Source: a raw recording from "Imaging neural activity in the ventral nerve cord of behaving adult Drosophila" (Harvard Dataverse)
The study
The authors open the dorsal thorax of adult flies so that nerve cord neurons and neck connective axons can be imaged by two-photon microscopy while the tethered fly moves its legs on an air-supported ball.

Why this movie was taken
It is one whole trial of many, collected to learn when Moonwalker Ascending Neurons (MANs), previously linked to backward walking by artificial activation, are naturally active. MAN>GCaMP6s; tdTomato adult female. Left: x-z cross-section of the neck connective; spots are axons, not individually identified. Cyan is GCaMP6s (calcium), red tdTomato (activity-independent), white both; shared changes or shifts suggest tissue motion, which is uncorrected. 0.104 µm/px horizontally; depth scale unknown. Right: infrared side view, with computed yellow tint where pixels moved; black where video is missing (it covers 0.8-245.4 s). 300 frames, 0.821 s apart, 0-245.4 s; each averages two scans, smoothed, with one behaviour snapshot, so steps and walking direction are not resolved. No air puff detected; no control group.

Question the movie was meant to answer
Does calcium in these axons change over the trial, do the axons behave alike, and do any changes relate to what the fly is doing?

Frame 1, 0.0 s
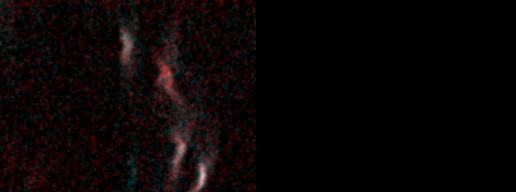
Moonwalker Ascending Neurons carry signals from the ventral nerve cord, where the leg motor circuits lie, up through the neck connective to the brain. Artificially activating them has been linked to backward walking, but that does not show when the fly uses them naturally, which is what this trial probes. When such a neuron fires, calcium enters through voltage-gated channels and GCaMP6s brightens, then fades over a second or more, so brief spike bursts should appear as slow, smoothed rises. tdTomato marks the same axons regardless of firing, so a rise in GCaMP6s alone suggests activity, while both changing together suggests the connective has shifted as the fly moves.

At the start, four labelled profiles cross the section, stretched in depth probably by the optics. They need not be four axons: the two deepest look alike, and may be one axon caught at two positions because each image averages two scans. The most dorsal-lying in this view and the deep ones carry both markers, whereas the one between them is dominated by tdTomato, with little GCaMP6s signal. That axon may have low resting calcium, but differing expression of the two reporters would look the same, so its later change matters more than this ratio. A faint GCaMP6s haze nearby is too weak to call an axon. Behaviour video has not begun, so what the fly is doing is unknown.

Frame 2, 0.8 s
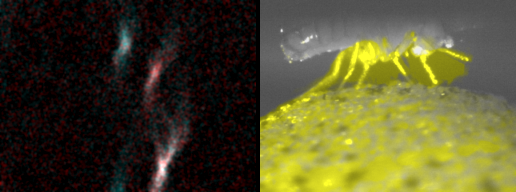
The fly is active as the behaviour video begins: several legs and much of the ball surface register movement while the abdomen does not, so the legs are probably driving the ball, although the direction of walking cannot be read.

The connective has moved as well. The labelled axons have shifted sideways by different amounts and now slant the other way, and the two deepest profiles are now one. They have probably rejoined as a single axon, so the lost profile does not mean an axon fell silent. Probably leg and body movement is pulling on the neck.

Against this shift, GCaMP6s has roughly doubled relative to tdTomato in the most dorsal-lying axon, while the middle one stays tdTomato-dominated. That could be a calcium rise in one axon, but a different slice through it might also change the ratio, so it must persist to count. The deep GCaMP6s haze is stronger and has moved with the axons, so it is probably real tissue, perhaps another axon.

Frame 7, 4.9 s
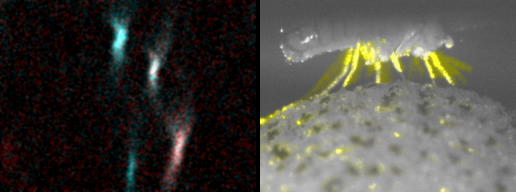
The two upper MAN axons probably fire a burst while the fly walks. GCaMP6s climbs relative to tdTomato in the most dorsal-lying axon and the middle one, which turns from tdTomato-dominated to about balanced, and both peak near 4.1 s. The gain persists through several shifts of the connective, so the earlier rise now looks more like calcium entry than a change of slice. The large deep axon holds roughly the ratio it started with, arguing against a global effect, while the deep GCaMP6s haze has sharpened into a thin profile, probably a fourth axon.

The legs and ball move continuously from the start of the video to 4.1 s, then the ball is nearly still at 4.9 s while the legs still register movement. Calcium is therefore highest in the last moments of walking and has just begun to ease at the halt, though it remains well raised. A slow sensor could be summing recent spikes, or the pair may report something about slowing or stopping; one episode cannot say.

The profiles repeatedly appear doubled and then rejoin, probably because tissue moves between averaged scans.

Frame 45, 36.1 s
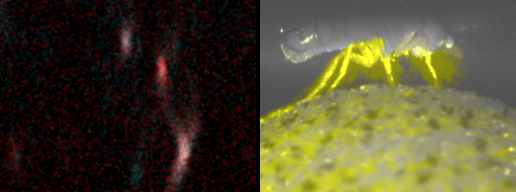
The two upper MAN axons probably fire in bursts well into each walking bout rather than holding one raised level. The fly walks from about 10.7 to 16.4 s, from 18.9 to 25.5 s and again from 32.8 s. In the first two bouts GCaMP6s stays low or keeps falling for four to six seconds, then more than doubles against tdTomato in both axons within two frames, at 14.8 and 24.6 s, and clears once the fly stands. The pair is still low at 36.1 s, three seconds into the third bout. The axons rise and fall together, as would be expected from shared input.

Both bursts coincide with a hitch in walking. At 14.0 s the legs sweep less, the ball slows and the abdomen moves; at 24.6 s the abdomen moves again as the connective jerks sideways. A jerk could change the slice, but the gain outlasts it by seconds. A change of leg action, not walking itself, may recruit the pair.

The large deep axon behaves differently. It gains little in the first bout, builds steadily from 19.7 to 24.6 s before the pair fires, clears at rest, and builds again by 36.1 s, so it may follow walking more directly.

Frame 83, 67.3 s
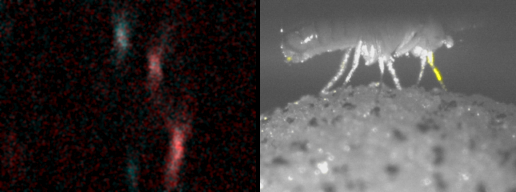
The MAN pair probably fires three bursts, all during walking. GCaMP6s jumps against tdTomato in both upper axons at 36.9-37.8 s, again at 43.5-44.3 s and again at 56.6 s, the last building to a peak near 59 s and declining slowly while the fly walks on to 64.0 s. The raised states at 41.0 and 46.8 s, with the ball nearly still, are the tails of the first two bursts: calcium is already falling and is low by 51.7 s. A foreleg swings at 46.8 s, but it does not reverse the decline. This repeated co-variation strengthens the case for shared input.

As before, the abdomen moves and the legs sweep differently as the pair is recruited, at 36.9, 43.5 and 55.8 s. The connective also shifts, but displacement alone should not favour GCaMP6s for seconds afterwards.

The large deep axon joins the first two bursts in part, clears at rest, stays tdTomato-dominated at the start of the third and rises only by 64.9 s, so it does not simply follow the pair. The thin deep profile brightens late in the second bout and stays bright to 49.3 s on a still ball, so it too may outlast walking.

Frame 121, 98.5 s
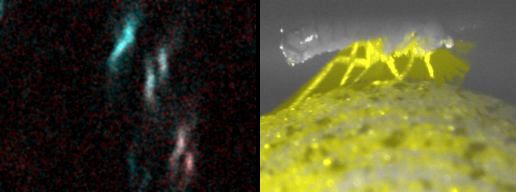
The MAN pair probably fires once in each of three walking bouts. The fly walks at about 68-75.5, 82-88 and 92-99 s, and both upper axons stay low for the first three to six seconds of each. GCaMP6s then rises sharply against tdTomato at 71.4-73.9, 86.2-87.8 and 97.7-98.5 s. The lows at 82.9 and 93.6 s fall early in a bout, and the still-raised level at 78.0 s, with the fly standing, is calcium clearing after the halt near 76 s. The pair keeps rising and falling together, which fits shared input.

Movement alone therefore does not set calcium, but its timing within the bout does seem to matter. At 85.4-86.2 and 96.9-97.7 s the legs sweep less and the abdomen moves just as the pair fires, though the first burst begins without an obvious hitch. A change in leg action, such as pushing at the ball, is a candidate.

The large deep axon gains GCaMP6s in all three bouts, peaking near 74.7, 87.8 and 98.5 s and clearing at rest. My view that it carries a wholly separate signal therefore weakens. The split profiles at 98.5 s probably reflect tissue motion, so that gain is less secure.

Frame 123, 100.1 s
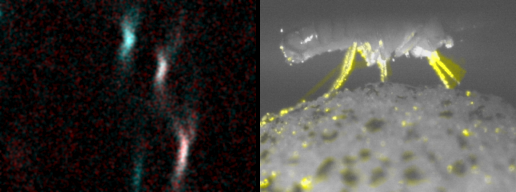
The MAN axons probably pass the peak of this calcium episode just before the fly stops driving the ball. At 99.3 s, with legs and ball still moving, the split profiles have rejoined into single ones, and GCaMP6s in the upper pair has already eased from its level at 98.5 s. The large deep axon is close to balanced there, which makes its gain at 98.5 s more secure and supports occasional shared input. By 100.1 s the ball is nearly still. The middle axon has eased further, the deep axon has barely changed, and the dorsal-most stays GCaMP6s-dominated, as expected from its higher ratio throughout.

A decline that begins during the last second of walking fits reduced firing with slow calcium clearance, although a small shift of the section could contribute. It resembles the declines into stillness at 67.3 and 78.0 s, so calcium generally clears after a halt, while the halt need not itself end the firing. The forelegs still move in front of the body, so leg motion has not stopped altogether.

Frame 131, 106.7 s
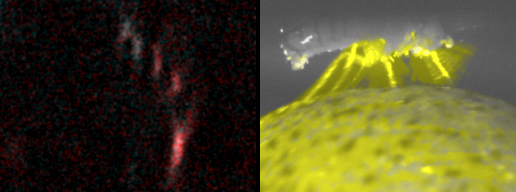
The MAN axons are probably falling quiet together, letting calcium clear while the fly stands still. From 101.0 to 104.2 s the legs and ball barely move and the axons hold almost the same positions, so this decline is unusually free of tissue motion. GCaMP6s drops within about 2.5 s in the middle and deep axons, leaving them tdTomato-dominated, and the thin deep profile nearly vanishes. The dorsal-most axon fades more slowly, reaching balance near 104.2 s. This makes the section shift I allowed for at 100.1 s less likely, and supports partly shared activity that includes the deep axons.

The abdomen tip bends down near 103.4–104.2 s with no GCaMP6s rise. The legs then restart by 105.9 s and drive the ball vigorously at 106.7 s, yet calcium remains low. Walking onset therefore comes without a detectable rise beforehand, although the slow sensor could still lag. The doubled upper axons probably reflect renewed tissue motion.

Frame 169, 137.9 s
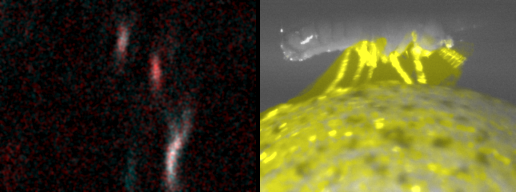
The MAN axons probably carry at least two activity patterns, because they now take turns in responding most strongly. First the upper pair fires: just after the legs sweep less and the abdomen moves at 110.8 s, GCaMP6s comes to dominate the dorsal-most axon and brings the middle one to balance by 111.6 s, while the large deep axon gains only a little. The pair's calcium falls from 113.3 s but slowly, and is still raised at 117.4 s, with the ball still and a foreleg extended and moving. It fades by 122.3 s as the fly stands. That is slower than the clearance after 100 s, so some firing may continue with the foreleg movement.

Walking resumes at 124.0 s with all axons low. The large deep axon then gains GCaMP6s steadily and is near balance from about 132 s to 137.9 s, where its single, continuous profile makes a motion artefact less likely. The upper pair makes only a small rise near 131 s. This reversal weakens my earlier case for one input shared across all the axons, although both still change in the same direction.

The thin deep profile is bright at 111.6 s, nearly absent during stillness and faint in later walking. Walking may drive it, but with so little tdTomato, tissue displacement cannot be excluded.

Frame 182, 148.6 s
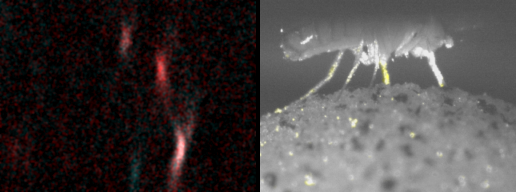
The large deep MAN axon probably keeps firing through one walking bout and into the next, while the middle axon stays quiet. Its GCaMP6s is about equal to tdTomato through 139.5-141.2 s, eases slightly when walking resumes near 142 s, and then holds at a steady, raised level until 147 s. Only when the fly stops does it fall, leaving the axon tdTomato-dominated at 148.6 s. The middle axon is tdTomato-dominated throughout and the dorsal-most one only drifts from near balance to tdTomato-dominated, which strengthens the case for more than one activity pattern. Tissue motion should not favour one reporter in a single axon for this long, although a shifted section could add to it.

The pause at 140.4-141.2 s is too short for a slow sensor to clear, so this axon's calcium fits a signal tied to walking, or to some feature of it sustained across both bouts. Walking without a burst in the upper pair shows again that walking alone is not what recruits them. The fly is nearly still at 148.6 s, yet the thin deep profile is visible; this may be lingering calcium rather than evidence against its link to walking.

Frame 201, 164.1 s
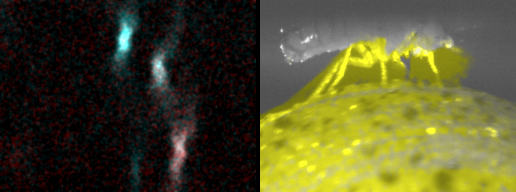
The MAN axons fall quiet at rest, then fire again well into a new walking bout, ending a long silence in the upper pair, which has fired no strong burst since about 113 s. The fly stands still through 153.5 s while the large deep axon's calcium clears and the upper pair stays tdTomato-dominated. Legs and ball move from 155.2 s, yet the pair remains low at 159.2 s while the deep axon creeps up. At 160.1 s the ball slows and the legs sweep less. By 161.7 s the dorsal-most axon is GCaMP6s-dominated and the large deep axon near balance, with only a small gain in the middle one. At 164.1 s the upper pair is brighter still while the deep axon dips, though that dip is small enough to be noise. The axons hold similar positions, so displacement is a poor explanation.

A delay of about six seconds is long for GCaMP6s, so walking onset is probably not the trigger; the hitch, speed or turning could be.

The thin deep profile fades at rest and returns with walking. Its presence at 148.6 s was probably lingering calcium, consistent with a link to walking.

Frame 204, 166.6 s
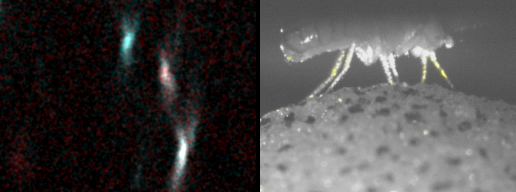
The large deep MAN axon's calcium reaches its peak as the fly brakes to a halt, just as the upper pair begins to clear. It already rose during this bout, and climbs from below balance at 164.1 s to near balance by 165.0 s, while the legs still move and the ball slows. The gain continues, with GCaMP6s slightly dominant, as the ball nearly stops at 165.8 s and holds as the fly stands at 166.6 s. Meanwhile the middle axon slips back to tdTomato-dominated and the dorsal-most dims but stays GCaMP6s-dominated, as would be expected if firing had stopped and calcium were clearing. A small shift of the connective could contribute, but opposite changes in neighbouring axons favour partly separate activity patterns.

Because the rise began during walking and the sensor is slow, the peak could report the last steps rather than braking itself. The deep axon was also high at the halt near 141.2 s, but there it had been high throughout the walking, and its fall during the halt after 100 s shows that stopping does not reliably recruit it. The thin deep profile again fades at rest, consistent with its tie to walking.

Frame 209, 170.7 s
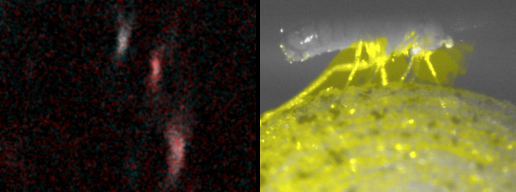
The MAN axons fall quiet while the fly stands, and calcium probably clears from the firing that ended around the halt. The large deep axon goes from slightly GCaMP6s-dominated at 166.6 s to clearly tdTomato-dominated by 169.1 s, and the middle axon loses its remaining GCaMP6s. The dorsal-most axon reaches near balance by 169.9 s; it looks last to fade mainly because its GCaMP6s starts about twice as high relative to tdTomato, since the pair declines at the same rate. Ball and axons hardly move until 169.1 s, so displacement is a poor explanation. The decline, with a time constant of roughly three to four seconds in the pair, is about what clearance took at earlier halts, so standing itself does not sustain any of these axons.

Leg movement restarts at 169.9 s and the ball is driven vigorously by 170.7 s, with a hindleg stretched far back, yet none of the three main axons gains GCaMP6s. This is another walking onset without a prior rise, although the sensor could lag. The deep axon's blurred dimming at 170.7 s affects both markers, so it probably reflects tissue motion.

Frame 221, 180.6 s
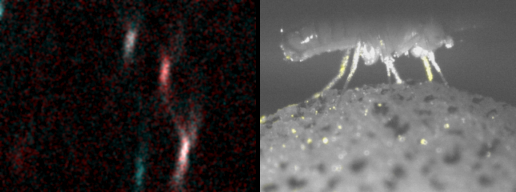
All three main MAN axons probably fire one shared burst during walking, then let calcium clear while the fly keeps walking. They are still low at 172.4 s, but within one frame, by 173.2 s, GCaMP6s dominates the dorsal-most axon and brings the middle and large deep axons to about balance. The rise comes about three seconds after leg movement restarted, so walking onset again seems not to be the trigger. The doubled profiles show that the connective jerks at that moment, but a shift should not favour GCaMP6s in all three, and the gain outlasts it.

Calcium stays high at 175.6 s as the ball slows, then falls in all three axons by 178.9 s despite vigorous walking. The dorsal-most axon is near balance when the fly stands at 180.6 s, having declined at about the same rate as its partner from a higher ratio. This joint rise suggests the axons sometimes share input despite their separate episodes. The deep axon shows no clear burst at this halt, weakening any link to stopping. The thin profile brightens near 176.5 s and outlasts the burst, consistent with its tie to walking.

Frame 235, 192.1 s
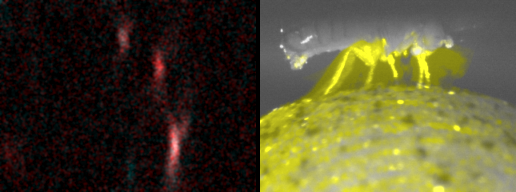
The MAN axons fire no large burst in this short walking bout, and all three then fall quiet as the fly stands. During walking at 182.2 s the large deep axon is tdTomato-dominated, while GCaMP6s shows only a slight gain in the dorsal-most axon. The deep axon recovers a little in the last second of walking, at 183.9 s, and keeps that level as the fly stops at 184.7 s, when the dorsal-most dims. This rise is small beside its earlier ones and begins while the legs still move, so it adds little to a link with stopping and could equally reflect walking.

Calcium clears by 187.9 s and stays low at 190.4 s, so standing itself does not sustain it. The axons blur and double at 186.3 s with the legs still, so something other than stepping can move the connective.

The abdomen tip bends down and walking restarts by 192.1 s. The deep axon regains a little GCaMP6s, too small yet to call a burst; the upper pair stays low, so abdomen movement alone does not recruit it. The thin profile fades at rest and faintly returns, again consistent with walking.

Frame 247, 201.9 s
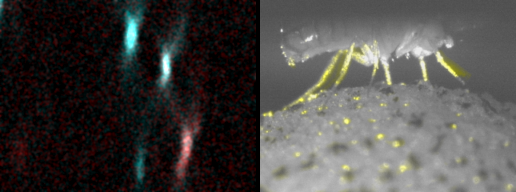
The MAN axons probably fire in sequence within one walking bout: the large deep axon first, then the upper pair. The deep axon's small gain at 192.1 s builds with walking to near balance at 193.7-195.3 s while the upper pair stays low. At 196.2 s the ball slows, the legs sweep less and the abdomen moves, and by 197.0 s the pair has switched to GCaMP6s-dominated. The deep axon looks lower there, but its profile is split and blurred by a jerk of the connective; by 197.9-198.7 s it is back near its earlier level before easing from 199.5 s. The axons therefore start several seconds apart, which favours partly separate drives, but they overlap rather than exchange activity.

The pair stays high for about five seconds, longer than clearance took before, so firing is probably sustained or repeated. A second abdomen movement and narrowing of the leg sweep at 200.3 s comes just before the pair brightens again. It remains high as the ball nearly stops at 201.9 s, with a foreleg still moving.

The deep axon fires mid-walk and is tdTomato-dominated at this halt, further evidence against a stopping signal. The thin profile is faint during walking but clear near stillness, which weakens its tie to walking.

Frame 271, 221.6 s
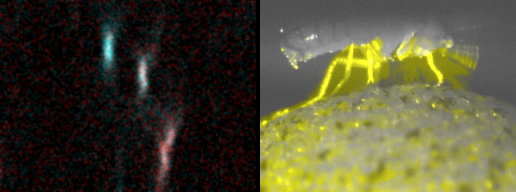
The MAN axons probably end their burst during walking, fall fully quiet at rest, then fire again in the next walking bout. Calcium stays high as the legs and ball restart at 202.7 s, then falls while they keep moving: the middle axon drops to balance by 205.2 s and is tdTomato-dominated by 208.5 s, with the dorsal-most declining in step from its higher ratio. The large deep axon holds a modest, level signal as the pair declines. The fly then stands at 211.7 and 215.0 s, and all three reach a low, tdTomato-dominated state; the deep axon simply declines through this halt, with no burst.

Walking from 215.9 s finds the pair still low, while the deep axon roughly triples its GCaMP6s relative to tdTomato by 217.5 s and holds it. At 220.8 s the ball slows, the legs sweep less and the abdomen moves, and by 221.6 s the dorsal-most axon is GCaMP6s-dominated and the middle near balance. This repeats the earlier deep-then-upper sequence. The deep axon may follow walking, while the pair needs something more, perhaps this change in leg action.

The thin profile disappears at rest and is only faint in renewed walking, leaving its tie to walking plausible but weak.

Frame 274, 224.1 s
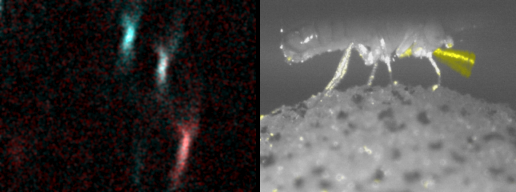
The upper MAN pair probably keeps firing as the fly walks and then brakes, so its calcium is still high when the ball stops. The dorsal-most axon stays strongly GCaMP6s-dominated, and the middle axon gains a little GCaMP6s at 222.4 s and remains near balance. Both double during vigorous walking, then rejoin by 223.2 s with the gain intact and persist through a sideways shift of the connective, so tissue motion does not explain the raised state.

The ball slows at 223.2 s and is nearly still at 224.1 s, while what is probably a foreleg keeps moving in front of the head. Pair calcium was also raised with a moving foreleg over a still ball at 46.8, 117.4 and 201.9 s. In those cases too, the rise had come during walking, and at the first two it was already falling, so the foreleg movement probably did not start it, though it might help sustain it.

The large deep axon keeps a modest signal that eases through the halt and stays tdTomato-dominated, which further weakens its link to stopping.

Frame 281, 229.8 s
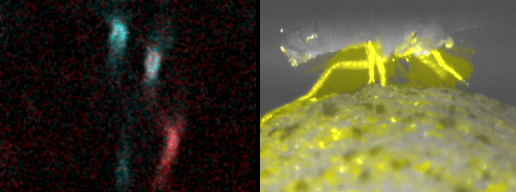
The upper MAN pair probably ends one burst around the halt and fires another about four seconds into the next walking bout. GCaMP6s eases in the middle axon at 224.9 s, although a foreleg still moves over the still ball, so foreleg movement did not sustain its signal. Legs and ball restart by 225.7 s, yet the pair keeps fading overall; by 228.2 s the dorsal-most axon approaches balance and the middle one leans toward tdTomato. At 229.0 s the legs sweep less and the abdomen moves, and by 229.8 s GCaMP6s jumps in both, about doubling against tdTomato while the ball still moves. As at 161.7 and 173.2 s, the delay argues against walking onset as the trigger, while a change of leg action remains the best candidate. Tissue motion splits the profiles at 229.0 s, but the rejoined axons keep the gain.

The large deep axon stays tdTomato-dominated throughout, so its drive is again separate. It need not fire before the pair, and walking does not always recruit it. The thin profile, lost at rest, returns strongly after walking resumes, which partly restores its tie to walking.

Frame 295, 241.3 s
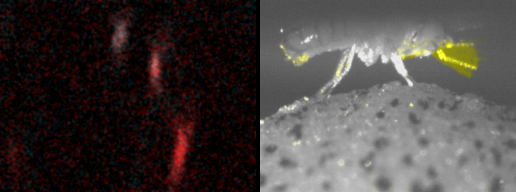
The upper MAN pair probably keeps firing briefly after the ball slows, then falls quiet while the forelegs go on moving. At 231.4 s the ball is nearly still, yet GCaMP6s strongly dominates the dorsal-most axon and keeps the middle one balanced; both hold at 233.9 s with slight ball movement. The middle axon turns tdTomato-dominated by 237.2 s, while the dorsal-most stays high to 235.6 s and loses its excess only by 239.7-241.3 s. Four seconds of high signal exceeds the usual clearance, so firing probably outlasted walking rather than merely leaving residual calcium. Steady, single profiles make displacement a poor explanation for the fall.

Foreleg movement, perhaps grooming or reaching, spans both the high and low states, so as at 224.9 s it does not by itself sustain the pair. Abdomen-tip movement at 241.3 s also brings no rise.

The large deep axon stays tdTomato-dominated throughout this halt, further evidence against a reliable stopping signal. The thin profile fades at rest, consistent with its loose tie to walking.

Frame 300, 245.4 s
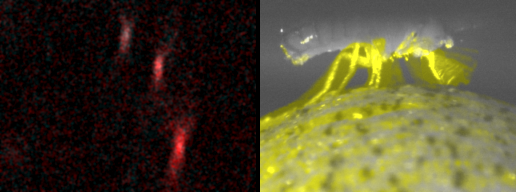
The MAN axons stay quiet as the fly stops moving its forelegs, pauses and launches another walking bout. The forelegs swing through 242.9 s, then lower and are almost still by 244.6 s, while the middle and large deep axons stay tdTomato-dominated. The dorsal-most axon drifts from near balance toward tdTomato, which probably reflects the last calcium from the previous burst clearing. All three remain single and nearly in place, so displacement is a poor explanation. Foreleg movement without a rise again argues that it is not enough to recruit these axons.

Legs and ball move vigorously at 245.4 s, yet no axon gains GCaMP6s. As at earlier onsets, no rise precedes walking, but the trial ends too soon to show whether a delayed burst follows.

Over the trial, calcium clearly changes. The upper pair rises and falls almost as one, and its strong bursts all begin during walking, usually three to seven seconds into a bout and often at a hitch in stepping, then clear at rest. The deep axon more often builds early in a bout and is partly independent. Backward walking remains untested here because direction is unresolved.

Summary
Moonwalker Ascending Neurons send axons from the nerve cord's leg circuits to the brain. When they fire, calcium entry brightens GCaMP6s against tdTomato, then clears over seconds. At 0.0 s the dorsal-most axon carried both markers and the middle one was tdTomato-dominated. This upper pair then fired about fifteen strong bursts, peaking near 4, 15, 26, 38, 44, 59, 74, 88, 98, 113, 165, 174, 198-202, 223 and 230 s, with a gap of nearly 50 s after 113 s. Each began during walking, usually three to seven seconds into a bout, and calcium cleared as the fly stood, with a time constant of about three to four seconds at most halts. The large deep axon usually built up during walking (19-25, 82-88, 92-99 s), was sustained through 132-147 s with the pair nearly silent, and cleared at rest. All were low during vigorous walking at 106.7 s and at the final walking onset at 245.4 s. The connective often shifted, but one-marker changes that outlast a shift are probably calcium.

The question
The movie answers it partly. Calcium changes clearly: compare low states at 0.0 and 245.4 s with raised ones at 98.5, 164.1 and 201.9 s. The upper pair co-varies almost perfectly (correlation 0.97, and similarly tight in three other flies of this dataset), so it probably shares input or is coupled. The deep axon is partly independent (correlation with the pair about 0.3-0.4). Behaviour matters: the deep axon correlates with walking more closely than the pair does, though it stayed low in the bout at 225.8-230.7 s. The pair fires within bouts, not at their onset, and its raised calcium on a still ball is mostly the tail of such bursts. Walking alone therefore does not predict the pair. Backward walking stays untested because direction is unresolved, in one trial without controls.

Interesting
Upper-pair bursts tend to start at a hitch in walking: the legs sweep less, the abdomen moves and the connective jerks (14.0, 85.4, 96.9, 110.8, 196.2, 220.8, 229.0 s). The pair may report a change of leg action such as pushing at the ball; elsewhere MANs were found to encode treadmill pushing and backward walking more than forward walking [PMC10076225]. Fairly sure of the association, which exceeds chance within walking; unsure of its meaning, and not every burst shows it. Score pushing and ball rotation at full video rate and align them to onsets across flies.

The deep axon rose without a strong pair burst (132-147, 192.9-195.4 s). MANs are labelled as a dorsal and a ventral pair, so it may be a ventral MAN with its own input, or another cell in this line. Fairly sure they diverge, unsure of identity; label single cells stochastically, trace them, and image with motion correction.

Pair calcium fell about half as fast as usual at two halts with prolonged foreleg movement (113-120, 231-243 s). Firing may persist with certain foreleg actions. Low confidence, since calcium fell as forelegs moved at 224.9 s and was back at baseline while they still moved at 242.9 s; track leg joints at high speed and see whether specific foreleg movements prolong the signal.

